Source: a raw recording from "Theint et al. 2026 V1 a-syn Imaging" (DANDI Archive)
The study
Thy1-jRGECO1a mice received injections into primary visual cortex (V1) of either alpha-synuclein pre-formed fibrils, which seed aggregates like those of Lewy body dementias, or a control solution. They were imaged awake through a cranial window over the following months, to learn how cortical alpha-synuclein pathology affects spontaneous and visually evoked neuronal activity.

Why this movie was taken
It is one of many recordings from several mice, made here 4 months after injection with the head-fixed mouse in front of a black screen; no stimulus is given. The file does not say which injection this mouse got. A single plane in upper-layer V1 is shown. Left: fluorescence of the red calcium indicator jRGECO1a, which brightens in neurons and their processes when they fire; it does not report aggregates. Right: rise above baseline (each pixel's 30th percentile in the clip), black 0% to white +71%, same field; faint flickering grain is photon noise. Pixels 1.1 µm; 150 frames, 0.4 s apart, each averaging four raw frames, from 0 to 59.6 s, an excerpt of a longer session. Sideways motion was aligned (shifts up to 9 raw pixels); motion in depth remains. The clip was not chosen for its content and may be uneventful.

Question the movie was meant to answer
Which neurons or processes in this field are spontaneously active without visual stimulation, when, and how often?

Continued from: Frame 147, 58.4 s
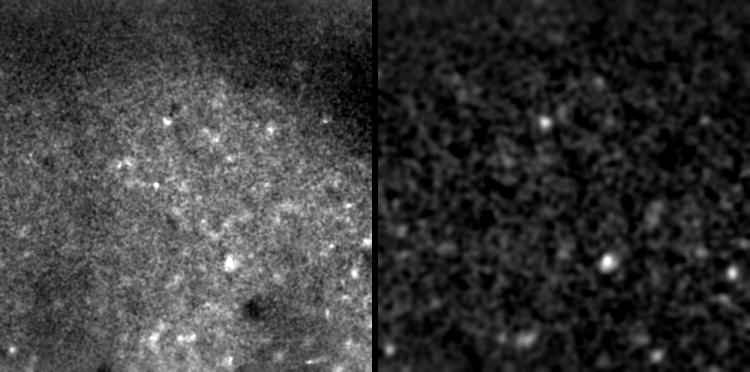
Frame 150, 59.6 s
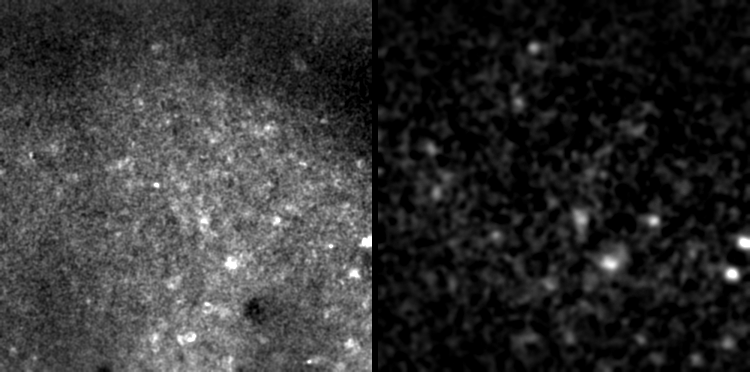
The clip ends in an active phase, with several sites firing at different moments. At 58.8 s the soma-like structure above and to the left of the vessel drops to near baseline and the lower right-margin one does the same, while the upper-middle site peaks and then fades by 59.2 s. The static texture and puncta stay at their usual level, so loss at some sites with gain at another suits cells taking turns better than tissue moving in depth. The soma-like structure returns at 59.6 s with a diffuse surround, about 16 µm wide in all, as renewed calcium entry into a cell body would look.

The structure cut by the right margin and the lower right-margin one return strongly at 59.2 s and are saturated by 59.6 s, so calcium is probably building there. The site right of mid-field fires again, intense at 59.2 s and weaker, not absent, at 59.6 s, little more than a second after its previous signal. Several neuron-sized structures are therefore repeatedly active without visual stimulation. The 0.4 s frames and some movement still prevent a spike count, and nothing here reveals which injection the mouse received.

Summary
Cortical neurons fire from ongoing cortical and thalamic drive even without a stimulus. Spikes or synaptic input admit calcium and jRGECO1a brightens; in anaesthetised Thy1-jRGECO1a mice it fades with a half-decay of only 0.11-0.18 s [PMC6181368], so a short burst can occupy one or two frames here. Most active structures measured about 8-9 µm, roughly twice the width of the static puncta and far wider than boutons, which suits small somata, parts of somata or thick dendrites. One of about 14 µm above and to the left of the vessel, visible at rest, is probably a soma. Activity was sparse for most of the minute, often none or one site at a time, but clustered into spells: 8.0-11.6, 48.4-52.4 and 56.4-59.6 s. In the first, eight to twelve of 55 measured sites were active together through most of the spell while the neuropil rose by up to 11%, more overlap than chance timing gives. The static tissue pattern was steady through most of these changes. It shows clear movement at 49.2-50.0, 51.2 and 57.2 s, and slight movement at 9.6-10.0 and 56.4 s.

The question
The movie answers this in part. Active without visual stimulation were the marginal body (8.0-11.2, 49.6-52.4 and 57.2 s), the site right of mid-field (14.4, 48.4, 57.6-58.0 and 59.2-59.6 s), the soma-like structure (48.4, 52.0-52.4, 56.4-56.8, 58.0-58.4 and 59.6 s), the upper-middle site (8.4-9.2, 15.6 and 58.4-58.8 s), the larger of the lower pair (25.2-25.6, 28.8 and 40.4-43.6 s) and two separate sites above the vessel (17.2-17.6 and 41.6-42.4 s; 31.2 and 41.6 s). Others gave one clear event, such as the lower-left one at 25.2 s. Somewhat more than half of the active sites were active at least twice, with about two clear events per active site in the minute. This counts only sites that brightened strongly and says nothing of silent cells. Spike numbers cannot be given, small movements leave single flashes uncertain, sites were not traced to whole neurons, and the recording cannot show an effect of alpha-synuclein.

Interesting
First, the population spells at 8.0-11.6 and 48.4-52.4 s each contain long firing of the marginal body, with other cells taking turns. Shared arousal or movement could recruit them; the slight tissue movement near 49-51 s fits that, but the cause is a guess. Pupil and running records would test it.

Second, some puncta, notably the central one, are bright from 0 to 59.6 s with little rise above baseline. They may be indicator held in lysosomes, as reported in these Thy1 lines [PMC6181368] and co-localised with LAMP-1 after viral expression [PMC4846379], or autofluorescent lipofuscin. I am fairly sure they are mostly static, but unsure what they are. Spectral imaging and lysosomal staining could tell.

Third, the diffuse neuropil signal swings by up to about 10% between frames (15.2-15.6 and 56.4 s) while static structures barely change. That favours shared activity of many fine axons and dendrites over focus or illumination, though I cannot exclude movements of less than a micron. A calcium-insensitive marker imaged alongside would settle it.

